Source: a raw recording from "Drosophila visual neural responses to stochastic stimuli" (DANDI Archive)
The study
The authors alter ion channel expression in single cell types of the fly's motion-detection circuit and ask how the timing of these inputs affects speed tuning. T4 (light edges) and T5 (dark edges) are direction-selective; T4 receives excitation from Mi1 and Tm3 and inhibition from Mi4 and CT1.

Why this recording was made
It is one of many, from flies with different manipulations and controls, and was not chosen for what it shows; it may be uneventful. This living female overexpresses the potassium channel slowpoke in Mi1. The optic lobe is imaged by two-photon microscopy (930 nm), with GCaMP6f in T4 and T5 (brighter when calcium rises). Left: fluorescence. Right: change from each pixel's 25th percentile in the clip (dF/F, -30.3% black to +395.3% white; dim pixels damped). The clip has 195 frames, 0 to 59.69 s, about 0.31 s apart, each averaging 4 raw frames, so faster changes are blurred; it covers raw frames 1-780 of 12762. Timing assumes 13 Hz (the series header says 3 Hz, taken to be an error). Stimulus type and times are not stored; stripes or uniform flicker are probably stray stimulus light. Frames appear already motion-corrected, which can leave black margins and jumps. Bleaching is uncorrected. Scale unknown; the view may be rotated or mirrored.

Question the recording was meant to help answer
How do T4 and T5 calcium signals respond during visual stimulation when Mi1 is altered, and does their speed tuning differ from controls?

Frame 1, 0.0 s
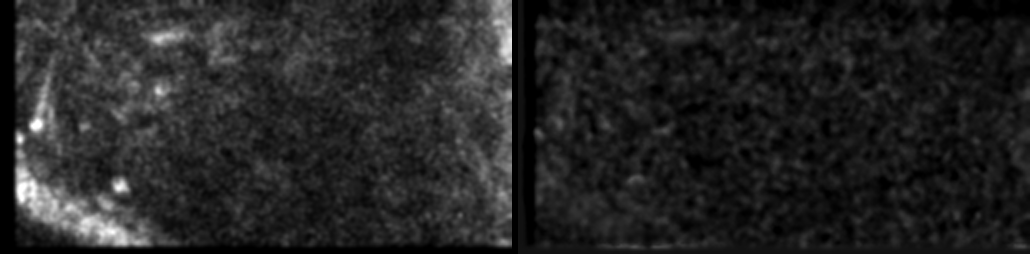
The T4 and T5 neurons filmed here through GCaMP6f are the first strongly direction-selective cells in the fly's motion pathway. T4 dendrites in the medulla compare signals from neighbouring points in visual space: Mi1 and Tm3 excite them, while Mi4 and CT1 inhibit them. T5 does the equivalent for dark edges in the lobula. From other work, axons of both types end in four lobula plate layers, each tuned to one of four directions. This Mi1 carries extra slowpoke, a calcium- and voltage-activated potassium channel, which probably shortens or weakens its depolarisation. Because T4 depends on the relative timing of its inputs, its preferred speed could shift. T5 does not take its main input from Mi1, so it should be less affected.

At this moment the labelled cells are close to resting calcium: dF/F is low and grainy throughout, with no organised layer or cluster active. Resting GCaMP6f signal outlines a broad, dim area, probably neuropil, with a brighter band at one corner, bright tissue along the opposite edge, and a few bright spots and a thin process that may be axons or neurites. Which neuropil each belongs to cannot be settled from this frame, nor whether a stimulus is on.

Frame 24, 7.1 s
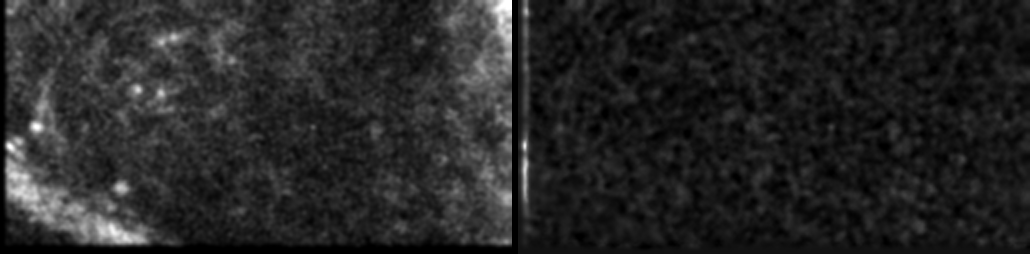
T4 and T5 stay near resting calcium through most of these seven seconds: dF/F remains low and grainy, and no layer or group of terminals rises and holds. One small patch far from the bright corner band is an exception. It brightens well above the grain at about 1.2 s and is weak by 1.5 s, as expected for a brief calcium event in a single neurite. A fainter haze appears mid-field at about 4.6 to 4.9 s, too weak to separate from noise.

The resting picture changes little. A second bright spot joins the one among the thin processes and persists, perhaps because the brain moved slightly in depth. The bright line at the dF/F margin is only a motion-correction edge.

The quiet cannot be credited to slowpoke in Mi1, since T5, which should still respond, is silent too. Other flies of this dataset, with different manipulations, are also mostly quiet between about 5 and 9 s, so the likely reason is that no effective motion was being shown.

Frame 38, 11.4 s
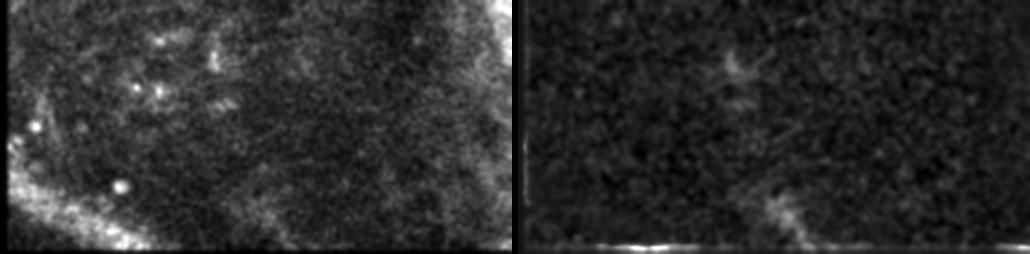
A restricted set of T4 and/or T5 neurites has now raised its calcium, the first organised activity in this recording. The cells stay at rest through 10.8 s. At 11.1 s a compact site lights up at the field margin. By 11.4 s the activity there has moved inward as a broader streak, and a second, separate patch has brightened beside the persistent spots. Each rise takes about one frame, which fits a GCaMP6f response to synaptic drive.

The drive is probably visual. In five other flies of this dataset, one a driver-only control, T4/T5 signals rise at about 10.5 to 11.7 s on the same clock, which spontaneous activity would not do. A uniform background also climbs from about 9 s, by the same amount in dim and bright tissue, so it is probably stray light from a brightening screen. That suits a light edge, the preferred stimulus of T4 (PMC7069908), though it does not identify these cells.

Most labelled tissue stays quiet, so only a few retinotopic columns or one direction-tuned layer are being driven. The earlier silence probably meant no effective stimulus. This reveals nothing yet about slowpoke in Mi1.

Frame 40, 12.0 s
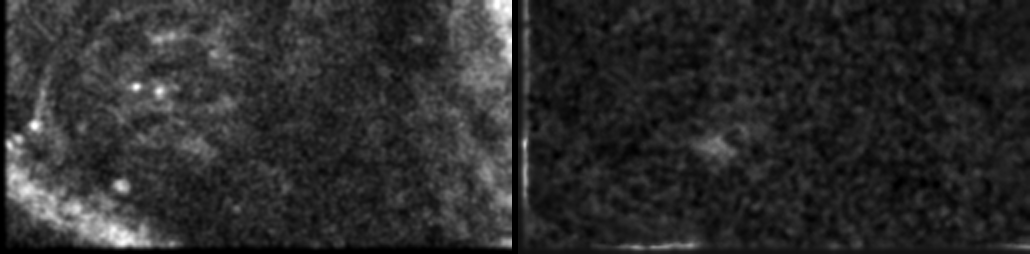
The active T4 and/or T5 neurites lose their calcium signal within about 0.6 s, while a different group becomes active further from the field margin. The slanted streak is already weaker at 11.7 s and gone by 12.0 s, as are the spots beside the thin processes. A compact new patch, visible in both raw GCaMP6f and dF/F, then rises from rest within one frame. The quick loss suggests brief drive followed by calcium clearance, since sustained input would probably have kept the same cells bright.

Activity began at the margin at 11.1 s, lay in the streak at 11.4 s and has now reached this patch, so it is moving steadily inward. That fits an edge crossing neighbouring retinotopic columns. The spots near the persistent ones lit early and out of this order, so they may belong to another layer or neuropil with its own map. No effect of slowpoke on response timing can be inferred without stimulus speed and controls.

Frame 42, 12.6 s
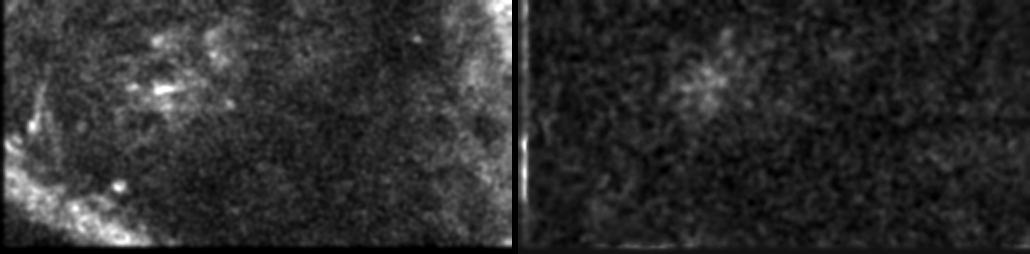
Calcium activity is now passing through neighbouring T4 and/or T5 neurites in sequence. The compact patch at 12.0 s gives way by 12.3 s to a slightly displaced streak with a faint extension. By 12.6 s the strongest dF/F lies around the persistent bright spots, while the starting site has returned to near baseline. Raw GCaMP6f also rises in several small spots there, probably dendritic or axonal branches of more than one cell.

This stepwise shift strengthens the idea that an edge is crossing adjacent retinotopic columns, driving each briefly before its calcium clears. Activity has taken about 1.5 s to pass from the field margin to the persistent spots. Only the early patch beside those spots remains unexplained by a single sweep. The corner band and the round spot beside it stay nearly fixed, so tissue movement cannot account for the shift. Without scale or stimulus speed, the rate of this passage cannot report speed tuning or a slowpoke effect.

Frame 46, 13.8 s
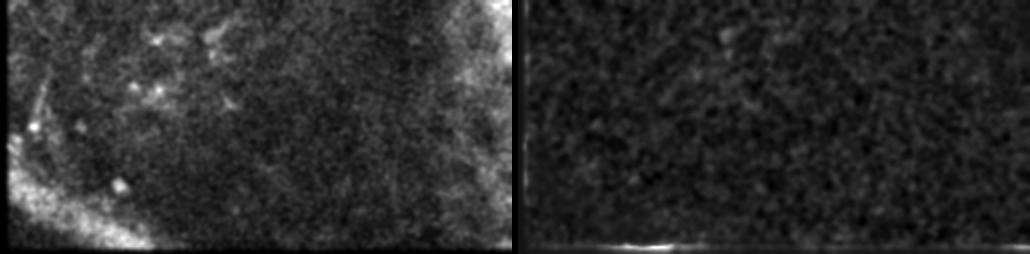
The T4 and/or T5 neurites furthest along the inward path are the last to respond, and the sequence of activity then mostly dies out. The cluster around the bright spots breaks up by 12.9 s into a small patch and a short row of spots, and is faint by 13.2 s. This decline over roughly half a second fits calcium being cleared after brief drive, with GCaMP6f's own decay slowing what we see.

One compact neurite beyond the cluster peaks at 13.5 s in both raw GCaMP6f and dF/F, at nearly twice its level one frame earlier, and falls by about half by 13.8 s. It had been rising weakly since 12.3 s, so its drive built up slowly before the peak.

Its late peak and its place at the inner end of the path extend the sweep by one more step, so the moving-edge reading gains support. From its first site at the margin to this one, activity took about 2.4 s. The edge may then have left the columns in this plane.

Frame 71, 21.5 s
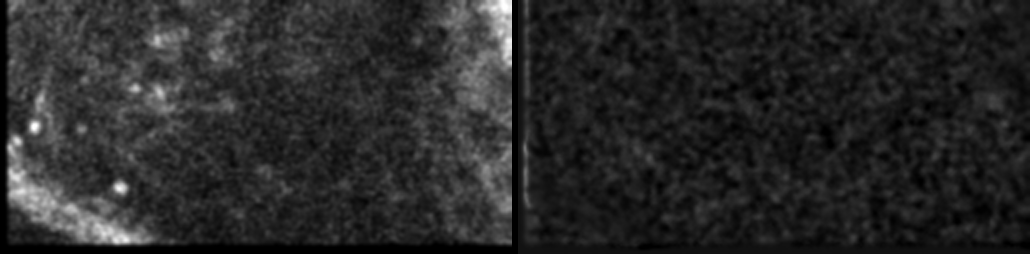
The T4 and T5 neurites have settled back to resting calcium, and no burst like the one at 11.1 to 13.5 s follows. Around the earlier active cluster, two or three small patches stay slightly above the dF/F grain, on and off until about 17 s, and are lost in it by about 18 s. GCaMP6f alone normally decays in well under a second, so this faint tail is unlikely to be indicator lag. It could be weak continuing input or slow calcium clearance. The overall tissue pattern stays almost unchanged, so a focus change is less likely.

The uniform background that rose with the burst stays high until about 20 s before starting to fall. As probable stray light, it suggests that the screen was left brighter than before, as after the passage of a light edge. The cells driven by that passage were then probably T4, although nothing here labels them. Their return to rest on a still-bright screen is expected of cells driven by motion rather than by steady light. Quiet cells reveal nothing about slowpoke in Mi1.

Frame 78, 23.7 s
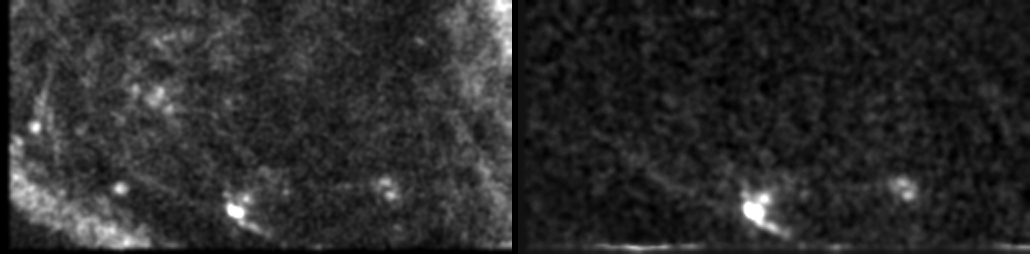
A second episode of calcium activity has begun in T4 and/or T5 neurites, in tissue apart from the earlier cluster around the bright spots. Apart from a weak, rounded rise near the opposite tissue edge that peaks at about 22.5 s, the cells stay at rest through 22.8 s. At 23.1 s a few small spots and a thin streak brighten at the field margin. By 23.4 s faint branches and a fine oblique process appear slightly further in. By 23.7 s one compact site with a short tail reaches the top of the dF/F scale, while a separate far cluster of small spots rises more weakly. The blob and tail probably belong to a terminal or branch with its neurite, so only a few cells need be strongly driven.

This weak-then-strong build-up fits local synaptic drive reaching new columns. It again begins at the margin, about 12 s after the first episode did. The other flies of this dataset also become active at about 23 to 25 s, so a visual stimulus is the likely cause. The established spots hold position, so movement cannot produce the signal. Slowpoke's effect remains untested.

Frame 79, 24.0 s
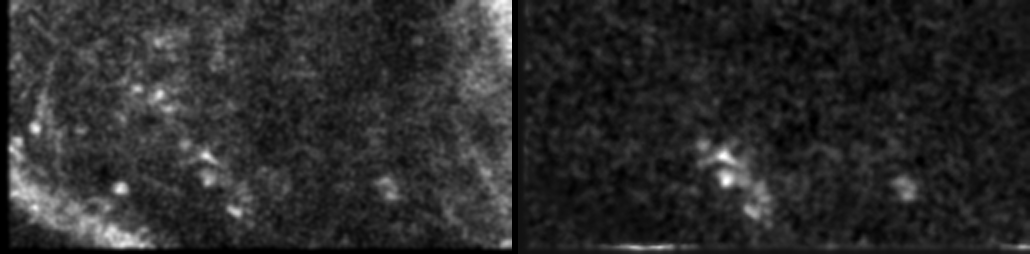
Calcium activity is moving to neighbouring T4 and/or T5 neurites, as it did in the first episode. The site that was at the top of the dF/F scale at 23.7 s has lost more than half its signal and its tail within one frame, about as fast as GCaMP6f can decay, so its drive probably ended abruptly. Beside it, further from the field margin, tissue that was at baseline now holds a compact spot and an arched, possibly branching process, both also visible in raw GCaMP6f.

The separate cluster keeps its place and much of its signal, as does the round spot by the corner band, so a focus jump is unlikely to explain the exchange. The cluster's slower decline also suggests that these cells are not all driven together.

A second stepwise shift inward from the margin, again toward the earlier cluster, supports an edge crossing adjacent columns in the same direction as before. The stimulus speed is unknown, so the rate of the shift cannot be read as speed tuning, and slowpoke's effect stays untested.

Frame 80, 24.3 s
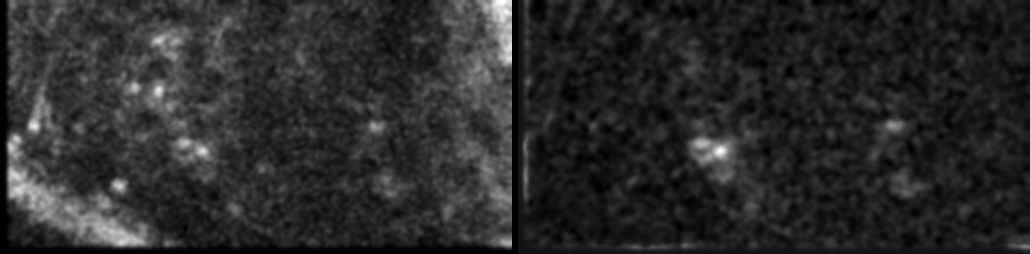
The active T4 and/or T5 neurites nearest the field margin have almost returned to rest, while activity continues in neighbours further in. The arched process loses its arms and its companion spot weakens, but its bright centre stays in place, and a smaller spot beside it strengthens in dF/F and raw GCaMP6f. Calcium is therefore clearing first at the trailing side of this group.

The separate cluster also weakens, and a compact neurite well beyond it, again away from the margin, rises from near baseline. Two separated groups shifting the same way at nearly the same time could mean that one edge is driving matching columns in two layers or neuropils. The leftover tissue motion is far smaller than the distance between these sites, so the shift is a change in which neurites are active. Without the stimulus speed, slowpoke's effect stays untested.

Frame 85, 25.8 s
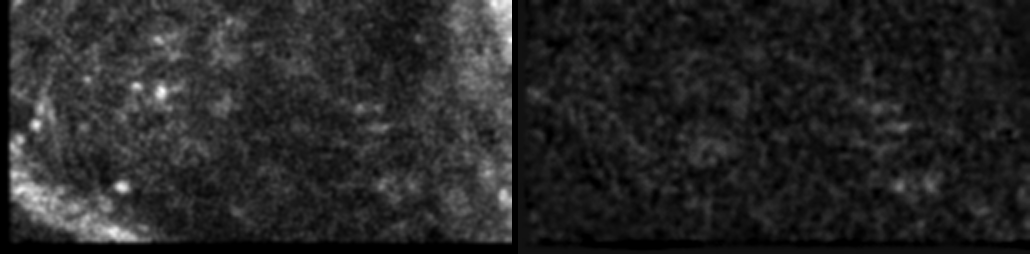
The second episode is dying down after its activity reached the T4 and/or T5 neurites around the persistent bright spots. The group active at 24.3 s falls to a faint string of dots by 24.6 s. At 24.9 s one of the persistent spots brightens and lengthens in both GCaMP6f and dF/F, then fades by 25.5 s, as expected if brief drive ended and calcium cleared.

This repeats the inward order seen at 11.1 to 12.6 s, reaching the same spots about 12 s later. The uniform background, which rose during the first episode, is now falling. If it is stray light from the screen, this edge is probably a dark one and the responding cells are probably T5 (PMC7069908).

The far group behaves differently. Its cluster and short parallel streaks, probably neurite branches, flicker from 23.7 s to 25.8 s without moving on steadily, so their drive is probably longer or repeated. They were silent in the first episode, as expected if they respond only to dark edges. A faint haze also lingers at the earlier site. Without control flies under known stimuli, none of this can be assigned to slowpoke.

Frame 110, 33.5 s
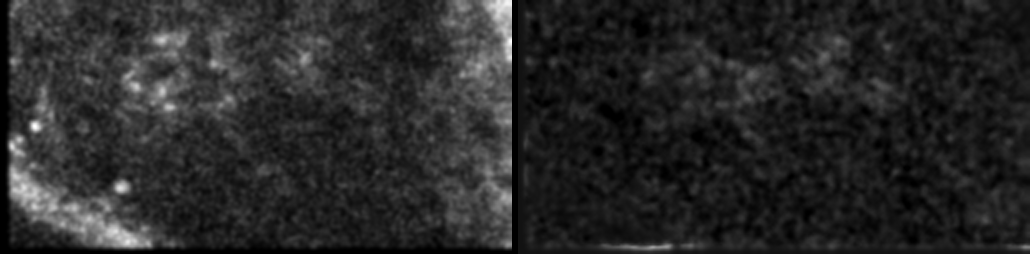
T4 and/or T5 neurites have begun a third episode of calcium activity, broader and weaker than the first two at onset. The far group is the last part of the second episode to fade, mostly by 27 s, with traces to about 28 s, and the cells then rest through 32.6 s. A few faint spots appear at 32.9 to 33.2 s. By 33.5 s GCaMP6f rises faintly in a loose band from the cluster of persistent bright spots to tissue further across the field, with extra small spots in the raw signal. Several neighbouring columns may be receiving weak input together, rather than a few strong input in turn.

The onset is again shared: in the other flies of this dataset activity rises between about 33 and 34 s. The uniform background had fallen to its lowest level by 28 s and begins to climb again at 33 s. If it is stray screen light, a second light edge is now crossing, and the responding cells are probably T4. The gap since the last onset is about 10 s, against 12 s before, so the sites that start an episode are not always the same. Slowpoke's effect stays untested.

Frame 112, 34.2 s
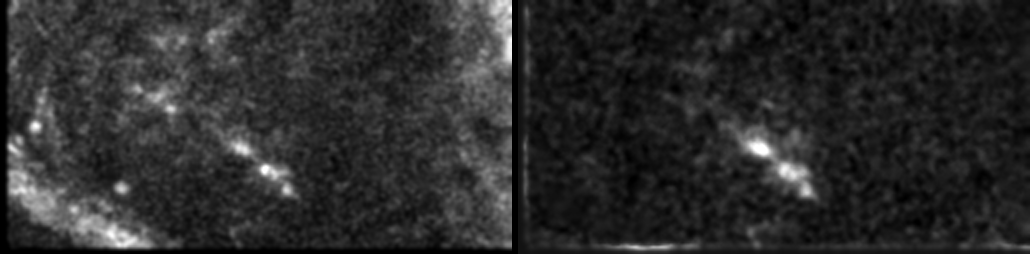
The third episode has narrowed from weak, widespread activity into strong calcium rises in a few T4 and/or T5 neurites. At 33.8 s the loose band gathers into small patches just beyond the persistent bright spots, and by 34.2 s three aligned spots joined by faint bridges rise in both GCaMP6f and dF/F, the brightest near the top of the dF/F scale. They may be swellings of one neurite or a row of terminals from neighbouring columns.

The brightest lies about where the leading patch was at 33.8 s, and two more have joined beyond it, while the earlier patches and the distant haze fade. Activity is thus advancing away from the persistent spots, whereas both earlier episodes ended near them. An edge moving in the opposite direction would do this, perhaps driving a differently tuned subtype. The round spot by the corner band holds its place, so movement is unlikely. Slowpoke's effect is still untested.

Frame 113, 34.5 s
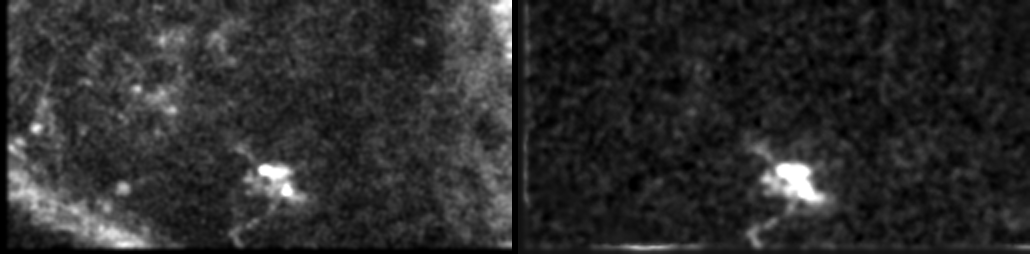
One compact group of T4 and/or T5 branches now carries the strongest calcium rise so far, as activity in the third episode moves on. The site that led at 34.2 s falls to a faint remnant within one frame. The two spots beyond it keep their places but brighten and merge, exceeding the top of the dF/F scale across much of the cluster, and are equally clear in raw GCaMP6f.

Smaller lobes light up beside them, and a thin process now runs from the cluster toward the field margin, where only its far end showed faintly before. This probably reveals the terminal or dendritic arbor of one or a few cells with its connecting neurite, the calcium spreading through it with depolarisation.

The handover continues away from the persistent spots, supporting an edge crossing columns. The round spot by the corner band barely moves, so tissue shift cannot explain such a rise. The uniform background has risen, as for a light edge, so these branches may well be T4. If so, extra slowpoke in Mi1 does not prevent strong T4 responses, which Tm3 input could help to support.

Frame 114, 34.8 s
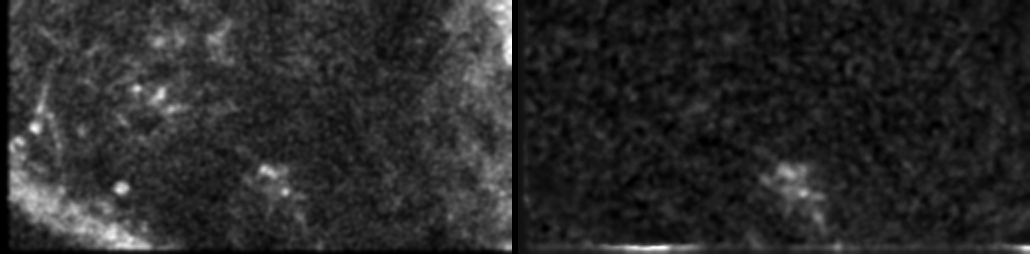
The strongly driven T4 and/or T5 branches are losing their calcium quickly, so their drive probably ended within about one frame of the 34.5 s peak. The cluster's mean dF/F falls from about 300% or more to under 120% in 0.3 s, a half-time of at most about a quarter of a second and close to the speed of GCaMP6f's own decay. What remains is a set of separate small spots within the same outline, probably varicosities or branch tips where calcium clears last, while the thin connecting neurite has almost vanished.

A small new spot with a short tail rises weakly just beyond the cluster, toward the field margin. It lies off the path of the faded neurite, so it may be a neighbouring cell. This continues the outward direction, though only faintly.

The resting structures near the corner change no more than between other neighbouring frames, so a focus shift probably did not produce the drop. Slowpoke's effect on decay cannot be judged without controls.

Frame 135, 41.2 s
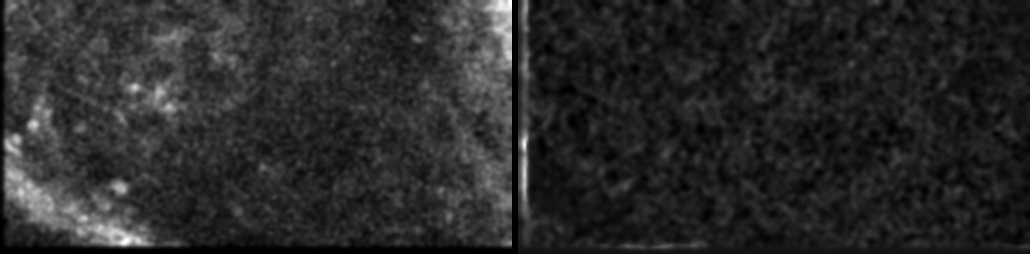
The strongly driven T4 and/or T5 branches have cleared their calcium, and the third episode is over. The cluster is almost at rest by 35.1 s and lost in the dF/F grain by 35.4 s, within about 0.9 s of its peak, and no faint tail follows as it did after the first episode. The persistent spots and corner processes look much the same throughout, so this is a real calcium fall rather than lost focus. The cluster also disappears from raw GCaMP6f, so these branches are nearly invisible at rest and quiet tissue may hold many more labelled neurites.

The weak spot beyond the cluster lingers near the field margin until 35.1 s, and nothing follows further out, where the view ends. A faint mid-field patch at 40.0 s is gone by 40.3 s, too weak to count.

The uniform background climbs to a plateau by about 36 s and stays there. If it is stray light, the screen was left bright by the edge, as after the first episode, and T4 and T5 ignore this steady light. This silence says nothing about slowpoke.

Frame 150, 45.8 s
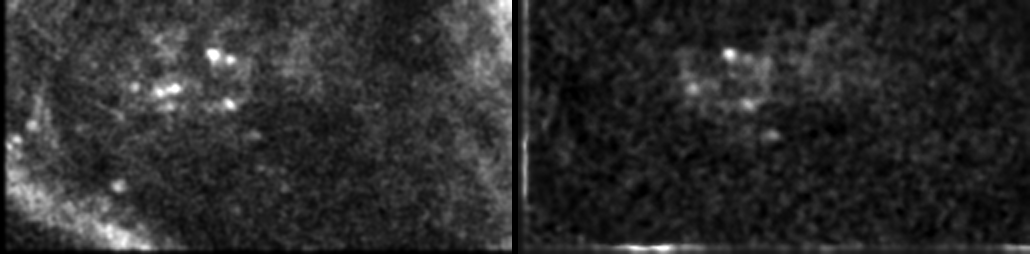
Several separate T4 and/or T5 neurites raise their calcium together, beginning a fourth episode. The cells stay at rest through 45.2 s, apart from one spot that brightens weakly at 44.3 s and fades over the next two frames. At 45.5 s several compact spots, among and just beyond the persistent bright ones, rise from rest within one frame, with a patch further mid-field. By 45.8 s the site that had flickered is the most active of at least four spots. They rise in both dF/F and raw GCaMP6f and are probably varicosities or terminals of different branches, while a weak haze further mid-field may come from many fine neurites.

This broad onset near the persistent spots resembles that of the third episode, as if several columns receive input at once. The tissue barely moves, so movement does not explain it.

Four of the five other flies also become active at about 45.5 to 45.8 s, and the driver-only control weakly a second later. This onset, like the earlier ones, is therefore probably set by the visual stimulus. Slowpoke's effect remains untested.

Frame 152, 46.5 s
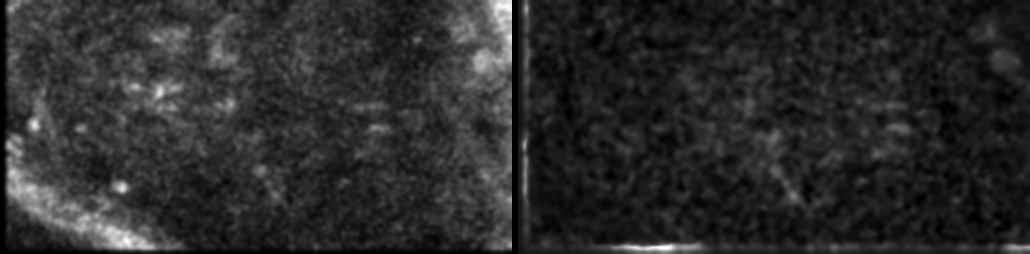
The fourth episode is moving outward through neighbouring T4 and/or T5 neurites, each group falling back within a frame or two. By 46.2 s the site that led at 45.8 s has dimmed, while sites further from it brighten and join into a branched patch. By 46.5 s that patch is nearly gone, and a thin oblique process is weakly active beyond it, toward the field margin. This matches the outward direction of the third episode, so an edge crossing adjacent columns gains support.

A separate far group joins in at 46.2 s as short parallel streaks, and by 46.5 s a second streak further along is stronger. These streaks were last active in the second episode and stayed silent in the first and third, so this group may answer only one edge polarity.

Two rounded patches near the opposite tissue edge also rise in dF/F and raw GCaMP6f. They could be large terminals or cell bodies. Slowpoke's effect stays untested.

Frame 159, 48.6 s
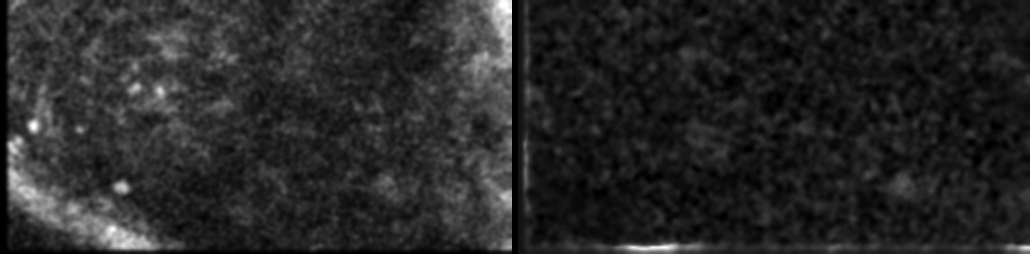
The fourth episode ends differently in the two groups of T4 and/or T5 neurites. In the outward-moving group, the oblique process brightens at 46.8 s with a bead at its outer end. By 47.1 s only a small spot just beyond remains, and it is gone by 47.4 s, so drive there was brief and took one more outward step. A second fine oblique process, the one seen at 23.4 s, also lights again at 46.8 s, so some of the same neurites are being reused.

In the far group, a compact site rises from baseline within one frame at 46.8 s, clear in dF/F and raw GCaMP6f. It is the site that was active at 23.7 s. It stays active in place until 48.3 s and is weaker, but still above rest, at 48.6 s. This is too long for GCaMP6f decay alone, so the terminal or branch probably receives sustained or repeated input. The streaks beside it flicker without advancing.

The uniform background is falling again, as in the second episode. If it is stray light, both were dark edges and this far group is probably T5. Its long response cannot be credited to slowpoke.

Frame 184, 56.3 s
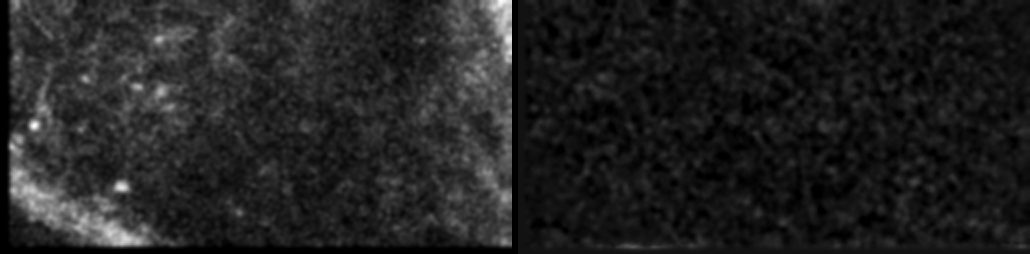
The T4 and/or T5 neurites are back near resting calcium, and this quiet stretch looks like the ones after earlier episodes. The far group is last to settle. Its sustained site brightens again at 48.9 s, then fades through 49.8 s, and faint signals around it last until about 50.5 s. In all, this site stayed above rest for about 3 s, nearly as long as in the second episode. A response that dips and recovers suggests continuing or repeated input rather than slow calcium clearance alone.

No group rises from then to 56.3 s. The tissue near the corner keeps the same appearance while the far site is active and after it fades, so depth movement probably did not produce the response.

The uniform background has fallen to its lowest level by about 51 s and stays there, as it did between 28 and 32 s. If it is stray light, the screen is dark and still, and the cells have no moving edge to answer. This silence reveals nothing about slowpoke in Mi1.

